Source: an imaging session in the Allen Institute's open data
# Inhibitory cells in visual cortex answer each image with one wave in a running mouse and ring at 4 Hz in a still one

This mouse either ran or worked. For minutes at a time it ran on its disc and let nearly every chance of reward go by. Then it stopped and licked for water. The pictures on the screen kept the same beat throughout, but the inhibitory neurons of its primary visual cortex treated them in two different ways. During running they answered each picture with one broad wave. During stillness they answered with three short beats, the last of which came while the screen was blank.

The surprise is which mode went with the task. The mouse earned almost all its water in the ringing mode, when its inhibitory cells were least active, although they identified the picture in both modes. While it ran, the cells signalled the events it was supposed to report, and its legs reacted to them, but it did not lick.

## The circuit and the experiment

Cortical inhibitory neurons form several families. Parvalbumin cells mainly inhibit the cell bodies of excitatory neurons, and somatostatin cells their dendrites. VIP cells mainly inhibit other inhibitory cells, especially somatostatin cells, which inhibit them in return. Layer 1 holds further types, including neurogliaform cells. Here all families carried the calcium indicator jGCaMP8s, so they could be watched together but not told apart. Every family name given to a group below is a guess.

Two-photon imaging followed 660 inhibitory cells in a 400 µm wide column, at eight depths from 35 to 300 µm, roughly layers 1 to 3. Activity is given as ΔF/F, the percentage by which a cell's fluorescence exceeds its baseline. Each depth was sampled 9.5 times a second. Because the depths were visited two at a time, the population as a whole was sampled four times faster.

The mouse, an adult male, was at a late training stage of a change detection task. One of eight natural images flashed for 250 ms every 750 ms, and a lick just after the image changed earned water. Licking too early postponed the change. No flashes were omitted. Five minutes of grey screen came before and after the hour of task, and a 30-second film, shown ten times, ended the session. All measurements come from this one session in one mouse.

## 1. Inhibitory cells were most active when the mouse was not working

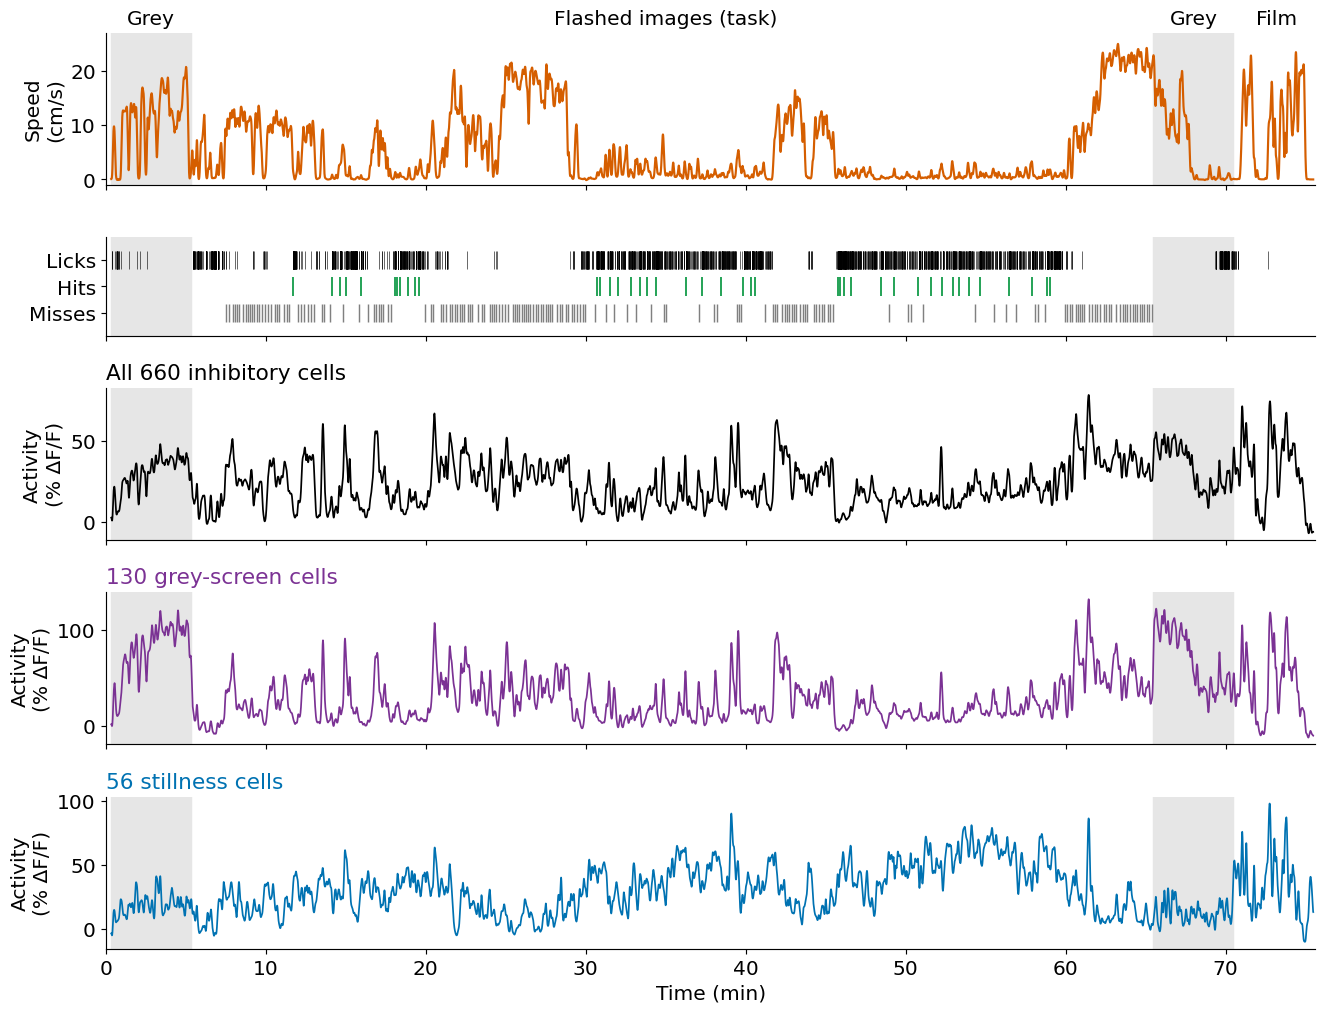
The mouse ran, at more than 5 cm/s, for 38% of the task and was nearly still for 43%. It caught 1 of the 130 changes that came while it ran, and 38 of the 81 that came while it was still. The two modes alternated several times, so this was more than a loss of thirst late in the hour. Even in the working mode its performance was modest. It licked in bouts about four seconds apart, answering 47% of changes and 24% of repeats when it had not just been licking. The timing of its licks alone would have caught 27% of those changes, so it was using vision as well.

The inhibitory population averaged 34% ΔF/F during running and 13% during stillness. Activity rose with speed in 68% of cells and fell in 7%, beyond what chance alignment of slow signals would give. Each cell kept its habit: the cells' couplings to speed in the two halves of the task correlated at 0.87. Coupling grew with depth, from a median correlation of 0.10 at 35 µm to 0.43–0.51 in the two deepest planes.

Running is known to recruit VIP, somatostatin and parvalbumin cells alike during visual stimulation (Pakan et al., 2016, eLife). Arousal signals and stronger drive from excitatory neighbours probably both contribute. In this animal, high inhibitory activity marked locomotion and was no sign of engagement in the task.

## 2. In stillness, the images set the population ringing

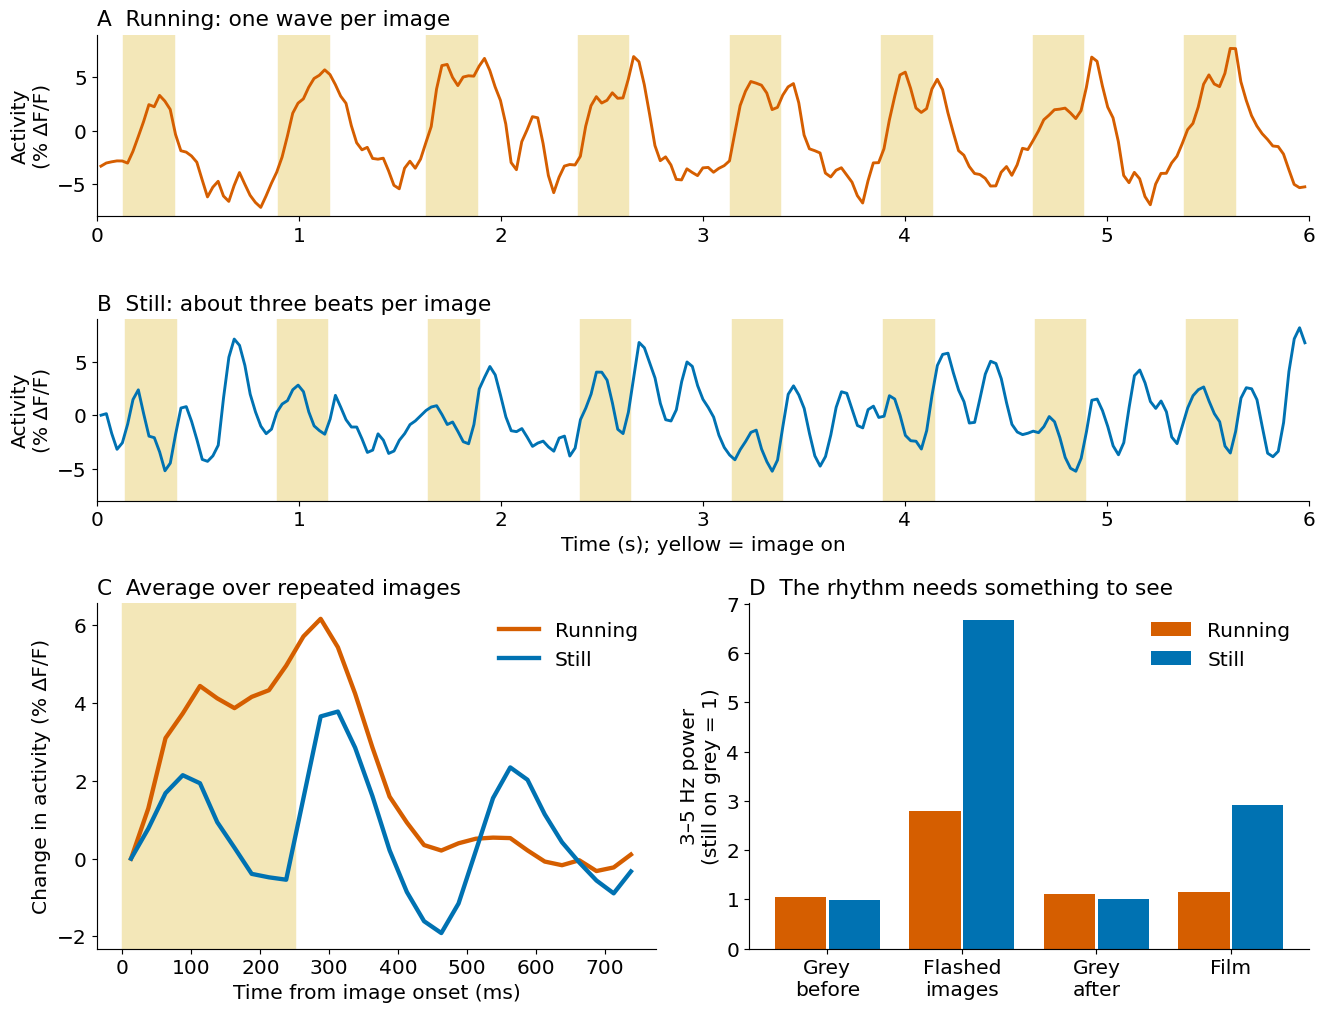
During running, a repeated image raised population activity by about 6% ΔF/F, in a wave that ended soon after the image did. During stillness the same images produced three peaks, at about 90, 300 and 560 ms, give or take a few tens of milliseconds. The first follows the image's arrival and the second its disappearance. The third has no event on the screen to explain it. Together they make a nearly continuous rhythm of 4 Hz, visible without averaging in the chosen examples above.

Across 1,526 running and 1,012 still flashes, the component at the flash rate shrank from 2.8% to 0.5% ΔF/F in stillness, while the 4 Hz component grew from 0.75% to 1.9%. Early licks made images repeat for longer in stillness, but most of this contrast remained after equal numbers of repeats. These flashes were free of licking, and the still mouse rang in every ten-minute block of the task. Stray light from the screen could produce neither a peak during the blank nor this dependence on behaviour.

The rhythm was widely shared. It was detectable in 91% of cells, and 96% of those peaked within 30 ms of the population. The surrounding mesh of inhibitory axons and dendrites rang just as strongly, most of all at depth, and its light leaks into each cell's signal. With that light subtracted in full, 57% of cells still followed the rhythm, which is the safer figure, and shallow cells rang about as strongly as deep ones.

Stillness alone was not enough. Taking three minutes of stillness on a grey screen as the reference, power at 3–5 Hz was 6.7 times higher during the flashes and 2.9 times higher during the film. Running brought these values down to 2.8 and 1.1. The film's fluctuations had no sharp frequency peak and barely repeated between showings, which suggests that the circuit generated them rather than copying them from the picture. The content of an image also mattered. The best image drove about 2.7 times as much ringing as the worst, which gave hardly any third beat, and the eight images ranked almost identically in the faint ringing left during running.

Familiar stimuli are known to evoke oscillations near 5 Hz in mouse visual cortex, and a model with strengthened recurrent connections reproduces them (Gao et al., 2021, Journal of Neuroscience). My guess is that this task happens to suit such a resonance. Image onset and offset lie 250 ms apart, and the next onset comes two such periods later, so every edge would push the circuit at the right moment. The exact frequency is therefore probably set by the screen. Whether any resonance lies in cortex or in its loop with the thalamus cannot be told here.

## 3. The cells identified the image almost perfectly in both modes

Each image held the population in its own pattern of activity, and about three quarters of cells had levels that depended on the image. A readout of all the cells, tested on stretches of the task it had not seen, named which of the eight images was repeating 98% of the time during running and 95% during stillness. Chance is 12.5%. Shallow or deep cells alone exceeded 90%, and a readout trained in one mode worked as well in the other. The pattern lasted through the blanks and usually gave way to a new image's by its second flash. It probably reflects input from differently tuned excitatory neighbours, smoothed by the slow decay of calcium.

Running did sharpen the fast part of the response. The brief rise that each flash added to the standing pattern named the image 66% of the time in running and 42% in stillness. Oscillations at 3–5 Hz reportedly reduce the responsiveness of visual cortical neurons (Einstein et al., 2017, Journal of Neuroscience), but losing the gain that running provides could explain this too. The rhythm was no weaker before hits than before misses, so the mouse could do the task with its cortex ringing.

## 4. The images held down a large group of shallow cells

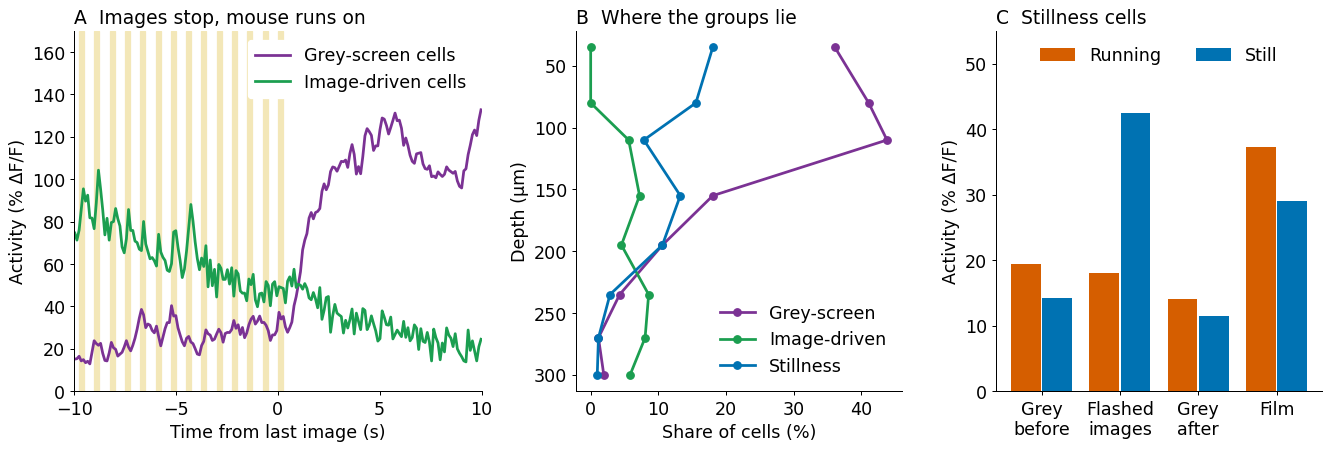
The task ended while the mouse was running, and it kept running, which separated the effect of the screen from that of locomotion. A fifth of the population, 130 cells, was much more active on grey than during the flashes, by over 20% ΔF/F at both the start and the end of the task. These grey-screen cells went from 36% ΔF/F in the last minute of flashes to 106% in the first minute without them. They began to climb at about the moment the next image was due, and were halfway up some 1.3 seconds after the last one appeared.

They were sharply layered, making up 41% of cells at 35–110 µm but only 2% at 235–300 µm. Speed did not explain their release, since at a matched 16 cm/s their activity still nearly doubled. Nor did the way they were chosen: of 166 cells picked from the start of the session alone, 94% rose at the end, against 66% of all cells.

Running and the images pulled these cells in opposite directions. On the final grey screen they averaged 101% ΔF/F during running and 39% during stillness. Among the flashes the values were 43% and 12%. Each single flash was followed by a dip of only about 4% ΔF/F, so most of the suppression was sustained, and half a second of blank was too short to lift it.

A smaller, mostly deeper group of 33 image-driven cells did the reverse, falling from 72% to 20% ΔF/F between the same two minutes. They had switched on within two seconds of the first image, but their fall was gradual and began before the last. None lay in the top two planes. Running raised them by 42 points during the flashes but by only 10 on grey.

This resembles the known opposition between VIP and somatostatin cells. VIP cells are suppressed by familiar images in this task and ramp up when an expected image is withheld (Garrett et al., 2020, eLife). They also prefer weak contrast, whereas somatostatin cells have the complementary preference (Millman et al., 2020, eLife). My guess is that the images recruit deeper inhibitory cells, which hold the shallow ones down, although the slow fall of the image-driven group does not match the abrupt release. The shallowest grey-screen cells may well include layer 1 types other than VIP cells.

## 5. A few cells preferred stillness, but needed something to see

Against the general trend, 56 cells clearly lost activity as speed rose, with correlations below −0.2. These stillness cells averaged 43% ΔF/F when the mouse sat through the flashes and 18% when it ran. The preference built up over the hour, as their level in stillness climbed from 23% to 52%. They too were mostly shallow, forming 14% of cells in the top three planes and under 2% in the bottom three. Only four were also grey-screen cells. Of the cells picked in this way from the first half of the task, 95% kept their sign in the second. The tissue around them brightened with running while they dimmed, which argues against contamination.

They were not simply reporting rest. With the mouse still in front of a grey screen they stayed at 11–14% ΔF/F. The film raised them to about 30% in stillness, but there running raised them somewhat further. Licking was not the cause either, since they were just as active between licks. They came on under the conditions that produced the strongest ringing, although within stillness they tracked its strength only loosely (rank correlation 0.3–0.4).

Molecularly identified interneurons that favour still, oscillating states are known, including subtypes of neurogliaform, VIP and basket cells (Bugeon et al., 2022, Nature). These may be such cells, excited by the images and inhibited by neighbours that running recruits. They could instead reflect engagement, because in this mouse sitting through the flashes and working were nearly the same thing.

## 6. Ignored changes reached both the cortex and the legs

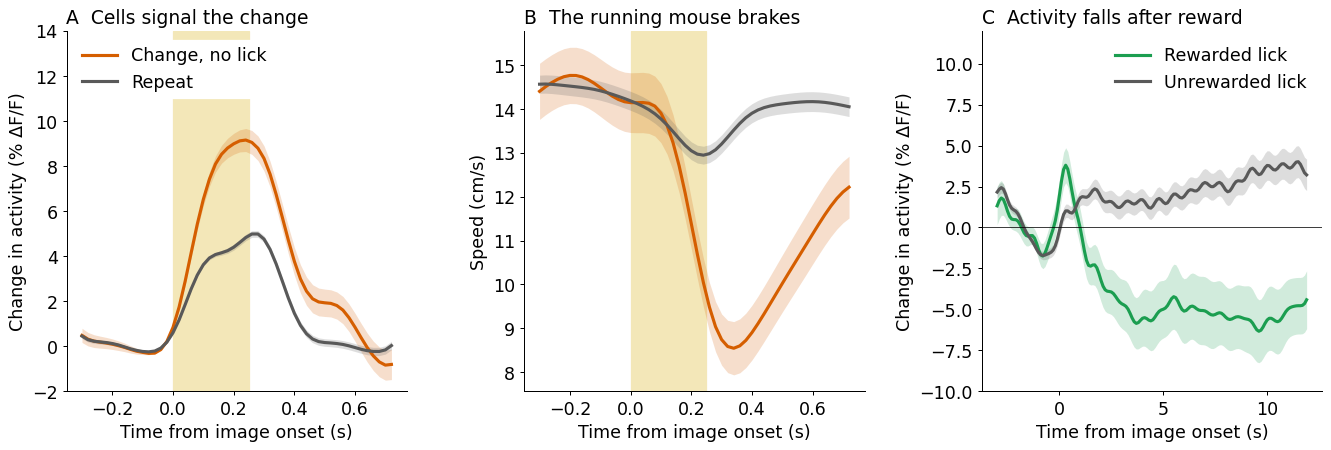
The response to an image depended strongly on the one before. On 120 changes that the running mouse let pass without a lick, the population response was 8.2% ΔF/F, against 4.2% for the same images as repeats. During running, 47% of cells responded significantly more to changes and 2% less. The excess appeared at all depths and was gone by the next flash. In stillness, the response grew from 2.1% to 6.8% ΔF/F, and a change weakened the 4 Hz beat by about 30%. A readout of the population ranked a change above a repeat 95% of the time in running and 91% in stillness. The simplest mechanism is adaptation: inputs carrying the repeated image weaken, and a different image arrives through fresh ones.

The mouse reacted to these supposedly missed changes. Its speed dropped from 14.5 to 9.1 cm/s, whereas after repeats it went from 14.4 to 13.7. Braking became distinct about 180 ms after the change, and it occurred for six of the eight images. The cells' extra response was already present in the first 120 ms or so, and a larger early response went with harder braking, though only weakly for a given image and starting speed. Slowing did not itself produce the response, because repeats on which the mouse happened to slow evoked no extra activity.

The misses during running were therefore largely not failures of the visual system to register the change. The braking may be an orienting reflex or the first step of a learned stop-and-lick sequence. In stillness, too, a bigger inhibitory response did not bring a lick. It was actually smaller on hits than on misses, 5.3% against 8.1% ΔF/F, a difference that was no longer reliable once image and prior state were allowed for. Something other than the size of this response decided the lick.

## 7. The population stayed quiet for over ten seconds after reward

After the 38 rewards earned in stillness, population activity fell within two to six seconds from 17% to 12% ΔF/F, just below its usual level in stillness. It was still low at fifteen seconds, although the bout of drinking typically ended before four. Activity fell significantly in 32% of cells and rose in 3%. After 196 unrewarded licks it instead edged up, from 14% to 16%. The difference survived allowance for starting level and movement, and also held against missed changes, but reward cannot be separated from drinking.

The grey-screen cells and the stillness cells both fell, while the image-driven cells did not. If the grey-screen cells include VIP cells, this is unexpected, since reward is reported to activate VIP cells across the cortex (Szadai et al., 2022, eLife). A brief burst could have been hidden in the response to the change. The lasting effect, however, was a decline. My guess is that arousal drops once the mouse has got what it was waiting for.

## 8. The same cells worked together without any stimulus

On the final grey screen, a single shared fluctuation accounted for 36% of the variance in activity and followed running speed closely, with a correlation of 0.85. Beneath it lay a finer, stable structure. With running, slow drifts and the population average removed, pairs of cells that fluctuated together on grey also did so during the task. The two patterns of pairing correlated at 0.53, against at most 0.04 when cells were shuffled within a depth. The resemblance to the film was 0.41.

These partnerships had little to do with which images the cells preferred, with a correlation of only 0.08. Spontaneous inhibitory activity thus showed little sign of rehearsing the pictures. More probably it reveals groups of cells that share a type, a local or modulatory input, or electrical coupling.

## What the session suggests

The inhibition in this column was not one signal turned up and down. Running on a blank screen favoured a shallow group, running among images favoured deeper cells, and sitting among images brought out a third group along with a shared 4 Hz beat. The identity of the picture, and the signal that it had changed, survived in both behavioural modes.

Stillness, licking and engagement went together in this mouse, and pupil size was not available, so their separate contributions remain open. The focal plane also drifted by 5–13 µm, which makes abrupt transitions and repeated alternations better evidence than slow trends. The clearest next test would be to vary the duration of the flash. If the circuit truly resonates, the third beat should keep its delay and weaken as the screen's timing moves away from 4 Hz.

